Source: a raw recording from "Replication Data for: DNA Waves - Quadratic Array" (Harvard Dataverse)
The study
Purified, fluorescently stained DNA solutions are pushed by pressure through a square array of fixed micropillars and filmed. DNA length (1 to about 166 kbp), concentration, buffer and pressure vary between recordings. There are no cells or enzymes.

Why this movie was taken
It is one of a pressure series (500 to 3000 mbar) with phage lambda DNA (48.5 kbp), 50 ng/uL in 0.1x TE; here the nominal pressure is 500 mbar. It was not chosen for what it shows. Widefield fluorescence, 10x, single panel. Grey is DNA-bound dye (YOYO-1 per the paper); brightness roughly follows local DNA amount and illumination. Dark spots in the lattice are pillars (pitch about 18 µm); walls are also dark. The field is probably mid-array, about 1.6 µm per pixel (inferred). 225 consecutive raw frames, 21 ms apart, 19 ms exposure, cover 27.70 to 32.42 s of a 60 s recording. Contrast is fixed for this movie (gamma 0.8) and not comparable with others. Flow direction and pressure switching times are not recorded; fluid may pass several pillars between frames; single molecules are not resolved.

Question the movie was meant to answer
How is DNA fluorescence distributed across the array at this pressure, and does it change over time?

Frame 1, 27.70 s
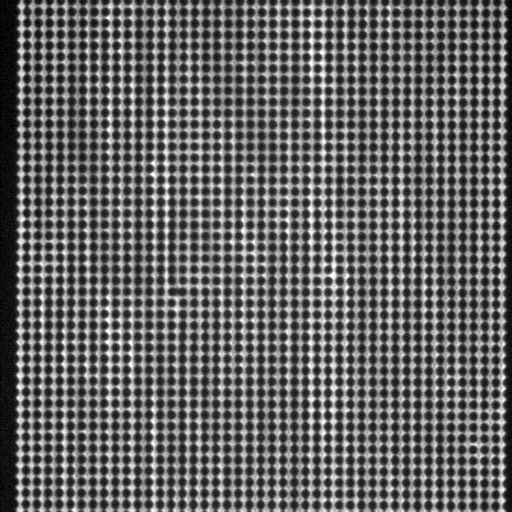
The system is a solution of long, charged polymers driven through a fixed obstacle course. Each 48.5 kbp lambda DNA molecule is about 16 µm in contour length, close to one pillar pitch, but at rest it coils to a micrometre or so. At 50 ng/µL the DNA is at about half the overlap concentration implied for lambda DNA in 5x TE (PMC10893274); the low salt of 0.1x TE should swell the coils by weakening the screening of their phosphate charges, so they are probably near overlap. Flow between pillars can shear and stretch the coils while thermal motion recoils them. In other polymer solutions, when stretching outpaces recoiling, elastic stress can destabilise even inertialess flow. The recording tests whether DNA stays evenly spread or organises into patterns at this nominally low pressure.

Here DNA already fills the gaps throughout the array, but unevenly. Several lanes between pillar columns, running parallel to the side wall, hold brighter DNA streaks many pillars long, whereas neighbouring lanes and some broader patches are dimmer. Such narrow, lane-by-lane contrast is hard to explain by illumination and suggests local enrichment, drawn out along the flow axis or simply smeared by fluid moving during the 19 ms exposure. One pair of pillars appears bridged, a possible local obstruction. A single frame cannot show whether the streaks move, persist or mark a flow direction.

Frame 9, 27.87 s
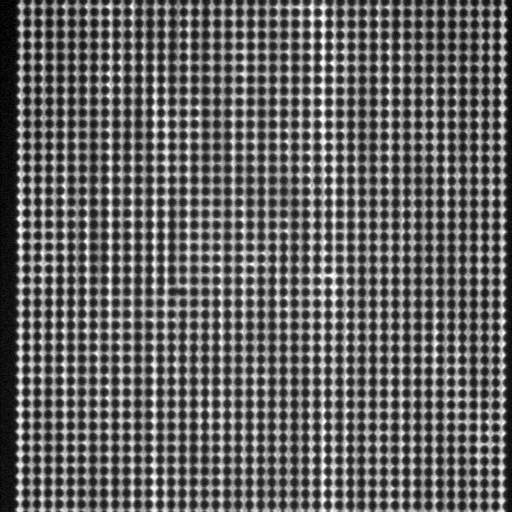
The flow is carrying unevenly distributed DNA through the array, upward in these views, so the streaks are moving parcels of fluid rather than a fixed pattern. They advance nearly five pillars per 21 ms frame, about 4 mm/s, and would cross the field in about 0.2 s. A DNA-rich parcel four lanes left of the bridged pillars climbs more than twenty pillars in about 0.1 s, and the dim patch in the upper middle is carried out downstream as richer fluid follows. Free lambda DNA diffuses at roughly 0.5 µm²/s in dilute solution, well under a micrometre in this interval, so advection dominates. Each 19 ms exposure smears a parcel over about four pillars, so a streak need not mean stretched DNA.

A group of lanes right of centre stays enriched while individual parcels pass through it, so upstream fluid probably keeps feeding this band. The bridged pillars stay dark and fixed, as expected for an obstruction, and a small bright spot in the enriched band also keeps its place, perhaps DNA held at a pillar. The unsteady parcels could come from elastic fluctuations or an uneven DNA supply; no regular wave pattern is evident.

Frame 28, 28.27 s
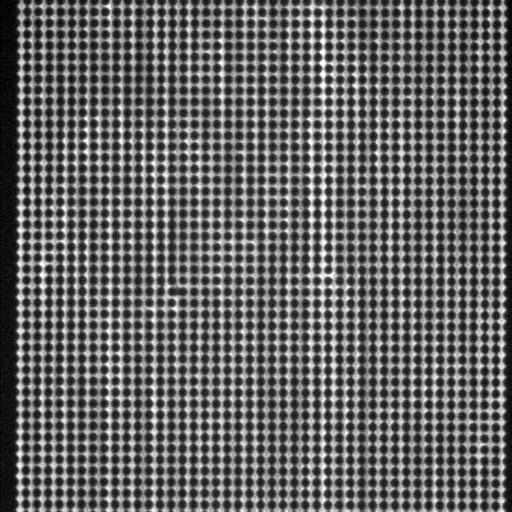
The flow keeps replacing parcels of DNA without changing its overall pattern, and two timescales now separate. Individual parcels pass a given pillar within a frame or two and leave the field in about 0.2 s: one DNA-rich parcel five lanes left of the bridged pillars rises almost twenty pillars between 28.10 and 28.18 s. The enriched band right of centre lasts through the whole interval while brighter and dimmer parcels ride along its lanes. A steady upstream source or a preferred flow path probably maintains it.

The bridged pillars cast a wake. The flow comes from below, and the blocked lane carries about a tenth less DNA signal above the bridge than below it, while the sheltered gaps between successive pillars of the column above its left pillar stay depleted. The same sheltered gaps just below the bridge are richer than usual, so DNA-rich fluid gathers on its upstream side. To the upper right, more of these gaps between pillars are bright. Published close-ups of square arrays show DNA building up and being shed in such pockets (PMC10893274), so their brightening need not mean that DNA crosses between lanes. The small bright spot in the band remains fixed, and no ordered waves appear.

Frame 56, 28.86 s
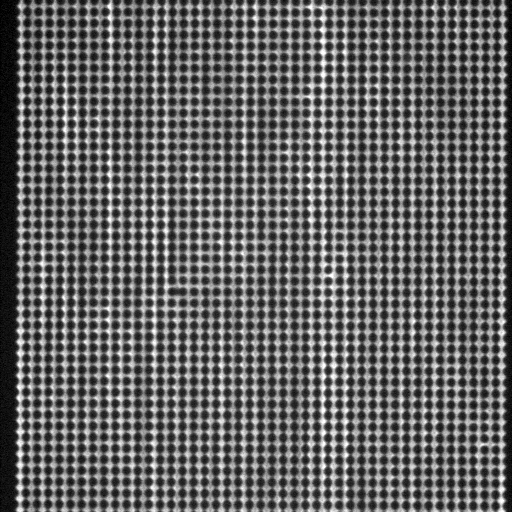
The flow continues its unsteady transport, and the bridged pillars act as a lasting local organiser of it. The blocked lane is DNA-poor downstream of the bridge, whereas the lane immediately to its left brightens on passing the bridge and stays bright for much of the way to the edge of the field. Fluid diverted from the blocked lane probably squeezes into this neighbour. The sheltered gaps above the left bridged pillar stay depleted beside it, so little DNA enters them sideways. In other polymer flows, stretched chains near an obstacle can strengthen such sheltering, but DNA stretching is not resolved here.

The parcels also become more pronounced as they travel. Brightness in the lanes varies by about 6% over time in the downstream part of the field but only about 4% upstream. Supply unevenness alone should be blended away by the pillars, so some of the unsteadiness is probably generated inside the array, as elastic fluctuations would do. A bright parcel four lanes right of the blocked lane shows the motion, climbing some fourteen pillars between 28.40 and 28.46 s. The enriched band and its fixed spot persist, and no coherent wave emerges.

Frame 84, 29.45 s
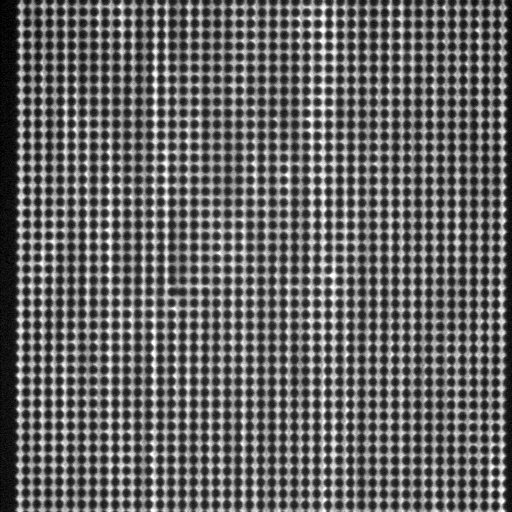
The flow keeps renewing the DNA in each lane within a tenth of a second, yet its larger pattern holds, as expected of a driven, fluctuating steady state. The DNA-rich stream beside the bridged pillars appears to step sideways because two things overlap. The second lane left of the blockage is rich upstream of the bridge, the nearest lane gains DNA as it passes the bridge, and separate parcels then light different stretches of each. Parcels themselves keep to their lanes: a pattern seen in one frame reappears about five pillars downstream in the same lane in the next, with hardly any match in the neighbouring lanes. The gaps above the left bridged pillar remain depleted.

The enriched band persists. The strongest parcel of the interval rides up its right-hand lane, about a fifth brighter than that lane's average, and covers some fourteen pillars between 29.17 and 29.24 s. Such passing parcels broaden or narrow the band briefly without shifting it. The fixed spot flickers from frame to frame but shows no lasting rise, so richer and poorer fluid passing it explains its changes as well as DNA catching and releasing. Elastic fluctuations and uneven supply both remain possible; no regular wave emerges.

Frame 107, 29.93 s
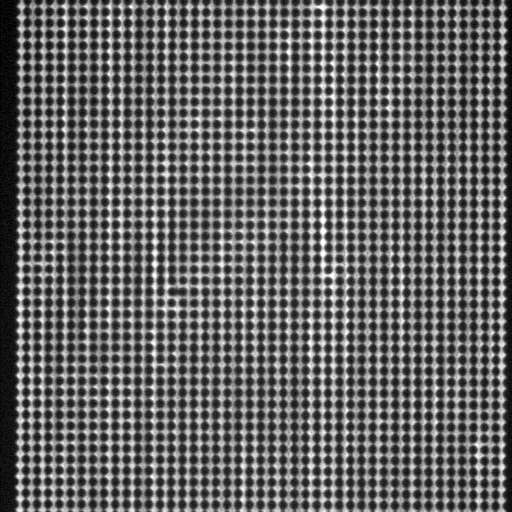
The flow keeps sending fresh DNA-rich and DNA-poor parcels along the lanes, but the overall distribution neither coarsens nor evens out. Six lanes left of the blocked one, a rich parcel rises about fifteen pillars between 29.45 and 29.51 s without changing lane. Apparent sideways steps, including the one beside the bridged pillars, are therefore better read as different parcels lying in neighbouring lanes than as a stream moving over. Near 29.87 s poorer fluid passes the enriched band's fixed spot, which drops to about 70% of its usual brightness for a frame or two and has recovered by 29.93 s, so the spot's brightness partly follows the fluid reaching it.

The sheltered gaps between successive pillars show a steadier order. The richest lie along an oblique line that runs from left of and below the bridge, past the bridge, to its upper right, with further rich patches around the band's spot and near the side walls. DNA lingers in these pockets for a few tens of milliseconds, longer than in the fast lanes. Local defects or small differences between pillars could fix where the pockets fill, while passing fluid and elastic fluctuations set their flicker. No regular wave appears.

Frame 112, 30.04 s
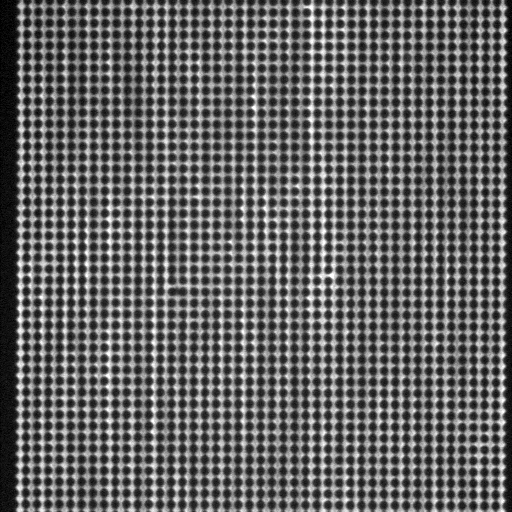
The flow delivers several distinct parcels at once, showing how short-lived each is compared with the main enriched band. One rich parcel rises three lanes left of the band and another eight lanes left of the blocked lane, each advancing nearly ten pillars between 30.00 and 30.04 s. The new lengthwise streaks between the bridged pillars and the band come from this upstream supply; they are not DNA shifted over from the stream beside the bridge, which is carried out downstream at the same time. Poorer fluid also passes through lanes toward the left wall. The sheltered gaps to the bridge's upper right start rich and lose DNA by the end, in step with the poorer fluid reaching them.

The enriched band survives this turnover. Its fixed spot dims to about three quarters of its usual brightness near 30.00 s and is restored two frames later, as expected if it brightens and dims with the fluid flowing past a pillar-bound feature. Gaps above the left bridged pillar are still depleted, so the wake outlasts any one stream. No travelling wave is evident.

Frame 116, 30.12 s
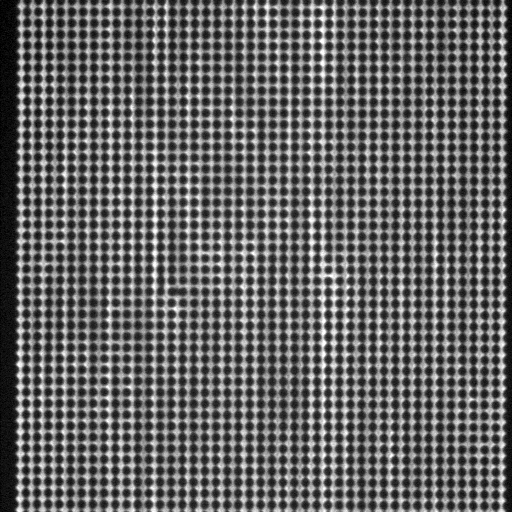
The flow now carries a DNA-poor parcel through the enriched band, the clearest single passage so far. In the band's third lane the signal falls 14 to 20% below that lane's average, and the deficit climbs about fourteen pillars between 30.06 and 30.12 s while neighbouring lanes of the band stay rich. The band's brightest lanes therefore appear to change sides, although its place does not move: a gap in the supply is passing along one of its lanes.

Left of the bridged pillars, a DNA-rich parcel arrives from upstream and runs up the second lane from the blockage, brightest once it is level with or beyond the bridge. It is a new parcel; the streaks between bridge and band meanwhile continue downstream and out of the field, so no DNA needs to have swung back across the array. The gaps above the left bridged pillar remain depleted.

The sheltered gaps to the bridge's upper right hold less DNA than usual on average, although a few beside the bridge brighten by the end. Their filling is intermittent, whether driven by elastic fluctuations or uneven supply, and no travelling wave is evident.

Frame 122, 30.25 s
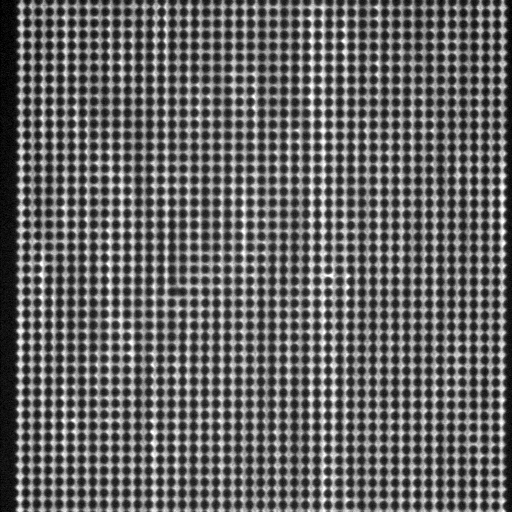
The flow carries the bright parcel beside the bridged pillars downstream and out of view within about 0.1 s, and poorer fluid follows it. The parcel keeps to the second lane from the blockage as it rises; the brightening seen in the adjacent lane is a separate stretch of DNA, so no switch between lanes is needed. Behind it, a DNA-poor parcel spans about three lanes a little farther left, near the level of the bridge. The gaps above the left bridged pillar stay depleted, so their sheltering does not depend on the stream being present.

The DNA-poor parcel in the enriched band moves on downstream and fades, and the band looks continuous again, which accounts for its apparent shift back. Near 30.23 s poorer fluid reaches the band's fixed spot, which dims for one frame and then recovers.

The sheltered gaps to the bridge's upper right are emptier than earlier in the recording by the end, whereas some toward the left wall, below the bridge's level, are relatively rich. The pockets therefore fill and empty separately across the array. The long-lived band and the fast passage of parcels persist without a clear travelling wave.

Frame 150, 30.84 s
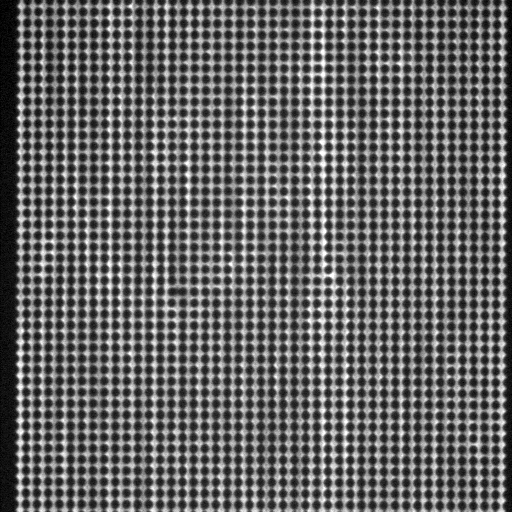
The flow repeatedly sends DNA-rich parcels past the bridged pillars on either side, and they keep arriving from upstream rather than being rebuilt in place. Five lanes left of the blocked lane one passes near 30.35 s, over a fifth brighter than that lane's average, and another climbs the band's right-hand lane between 30.57 and 30.63 s. Near 30.80 s a rich parcel several lanes wide lies between bridge and band, and sheltered gaps there brighten with it. The blockage therefore does not draw parcels to one side only. Its lasting effects are the DNA-poor wake in the blocked lane, the depleted gaps above its left pillar, and the gain in the lane immediately to its left.

The enriched band is spread over about four lanes upstream of its fixed spot and is concentrated mainly in two downstream of it. Because the fluid moves from the wider part to the narrower, streams merge or weaken in their outer lanes near the spot; they do not split there. A pillar-bound feature could help, but the spot and the narrowing may simply coincide. Elastic fluctuations and uneven supply both remain plausible, with no clear travelling wave.

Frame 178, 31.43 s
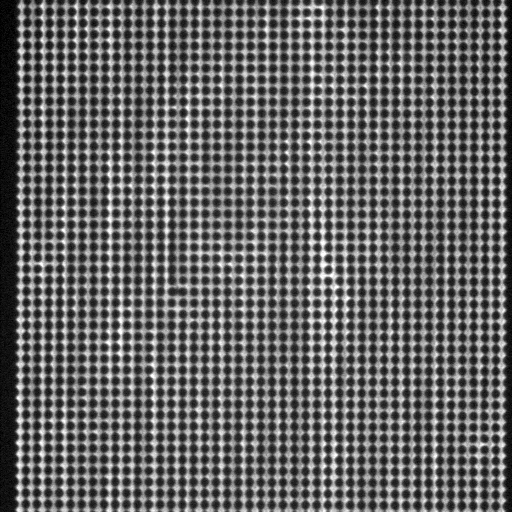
The flow keeps renewing the streams left of the bridged pillars, with parcels passing in several lanes. Near 31.1 s two arrive almost together: one five lanes from the blocked lane, and one in the second lane from it, which rises almost twenty pillars from well below the bridge to beyond it between 31.11 and 31.20 s. Streaks that seem to alternate between the two lanes nearest the blockage fit such successive passages. The lane nearest the bridge still gains DNA on passing it, while the blocked lane loses about as much, and the gaps above the left bridged pillar remain depleted, so little DNA seems to enter them sideways.

The enriched band keeps its average place. Below the fixed spot its DNA is again spread across several lanes and beyond the spot mainly across two, so the streams narrow along the flow here too.

A few sheltered gaps to the bridge's upper right brighten, although together they hold slightly less DNA than usual, and some near the lower right wall stay rich. Defects could set those places, while elastic fluctuations or uneven supply set the timing; no travelling wave is evident.

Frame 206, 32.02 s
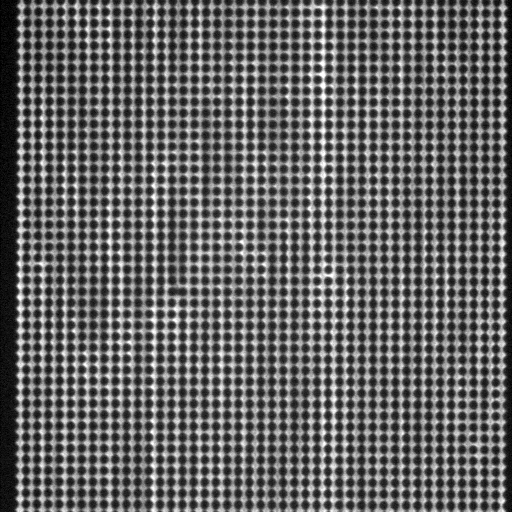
The flow still carries streams past the left of the bridged pillars as a succession of parcels, with no sign that turnover has slowed. The nearest lane looks bright for longer because it is always enriched beyond the bridge; its fluctuations lose nearly all memory within about 0.1 s. Four lanes left of the blocked lane, a rich parcel passes downstream of the bridge near 31.5 s, about a fifth above that lane's average.

The enriched band is bright across two lanes downstream of its fixed spot and broader upstream, so its DNA narrows into fewer lanes along the flow. Fluid may gather DNA from neighbouring lanes, although the outer lanes could also lose it to mixing.

Near 32.0 s the sheltered gaps to the bridge's upper right reach some of their highest DNA levels, so these pockets fill together over several frames. Gaps just below the bridge are also rich, as they have been throughout, while those above its left pillar stay depleted. With the flow coming from below, DNA gathers upstream of the bridge and the depleted side is its wake. Elastic fluctuations remain possible; no travelling wave is evident.

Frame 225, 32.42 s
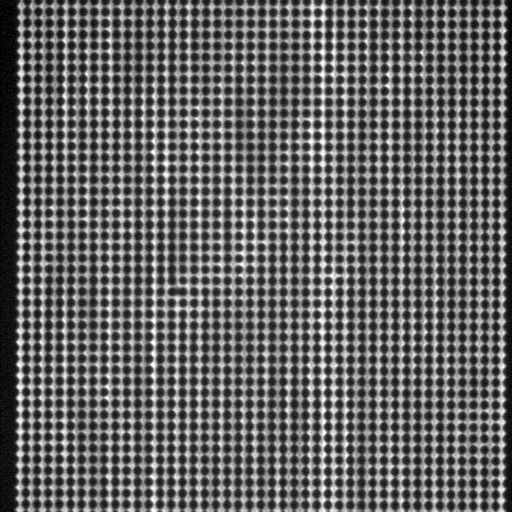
The flow ends the recording still carrying DNA-rich and DNA-poor parcels, with no settling toward uniformity and no growth into a larger pattern. A strong parcel nine lanes left of the blocked lane rises more than twenty pillars between 32.04 and 32.15 s, ending about a fifth above that lane's average. Left of the bridged pillars, bright stretches in the two nearest lanes are parcels passing side by side, so a stream can look stepped without crossing over.

The gaps above the left bridged pillar remain depleted and those just below the bridge remain rich, as expected for a wake downstream and DNA gathered upstream.

The enriched band occupies two lanes beyond its fixed spot and several before it. The spot dims to about three quarters of its usual brightness near 32.25 to 32.29 s and then recovers, again following the fluid that passes. Over 4.7 s the average brightness and the unevenness hardly change, so DNA stays in a fluctuating steady state: supply paths and defects probably set where the lasting streams lie. The fluctuations grow along the flow, which favours elastic or pillar-driven unsteadiness adding to uneven supply. No travelling wave was evident.

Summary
Pressure-driven flow carries lambda DNA between fixed pillars, where shear can stretch the coils while thermal motion recoils them. The fluid moves upward in these views: DNA-rich and DNA-poor parcels advance nearly five pillars per 21 ms frame, about 4 mm/s, and cross the field in about 0.2 s. They keep to their lanes, so streaks that seem to switch lanes are mostly different parcels passing. The 19 ms exposure smears each over about four pillars. Beneath this traffic lies a pattern that hardly changes from 27.70 to 32.42 s. An enriched band right of centre spreads over about four lanes upstream of a fixed bright spot and mainly two downstream. A bridged pair of pillars casts a wake: the blocked lane loses about a tenth of its DNA signal, the lane to its left gains a similar amount, and DNA gathers just upstream. Sheltered gaps between successive pillars hold DNA for tens of milliseconds and are richest along a fixed oblique line through the bridge. Fluctuations in the lanes grow along the flow. Chain stretching was not seen.

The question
This movie answers it well for distribution and only partly for cause. DNA fluorescence fills the whole array but is uneven, and more than half of the unevenness is stationary (27.70, 28.86 and 32.42 s). The rest changes within tens of milliseconds as parcels are carried through, as when a DNA-poor parcel climbs one lane of the band around 30.06 to 30.12 s. Overall brightness and unevenness show no trend over 4.7 s. No regular wave appears and no frequency between about 0.4 and 8 Hz stands out; slower cycles cannot be judged. Flow direction comes from the motion of the parcels, and in companion recordings the speed rises to about 9 pillars per frame at 1000 mbar and 15 at 2000 mbar, as expected for carried fluid. The movie cannot give absolute DNA concentration or chain stretching.

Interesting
First, the bridge gathers DNA upstream, diverts it to one side and leaves a DNA-poor lane that has not recovered at the field's edge, over twenty pillars away. I am confident of the wake and its direction, less sure why the left neighbour gains more than the right. Reversing the flow, adding tracer beads and building deliberate bridges would test it.

Second, fluctuations in lane brightness grow from about 4% upstream to 6% downstream in all parts of the recording. Uneven supply alone should be blended away, so the array probably generates some of the unsteadiness. I am confident of the growth and moderately sure of this reading. Short DNA at the same flow speed, where elasticity should be weak, would test it.

Third, the sheltered gaps are richest along a steady oblique line through the bridge, and the band narrows as it passes the fixed spot (27.70 to 32.42 s). Other work sees DNA collect and shed in such pockets, and flow states fixed in place where pillars are disordered (PMC10893274). I am confident the line is stationary; its cause is a guess, and small differences in pillar shape are a candidate. Mapping the pillars, rinsing with DNA-free buffer and using a fresh device would show whether geometry or retained DNA fixes it.

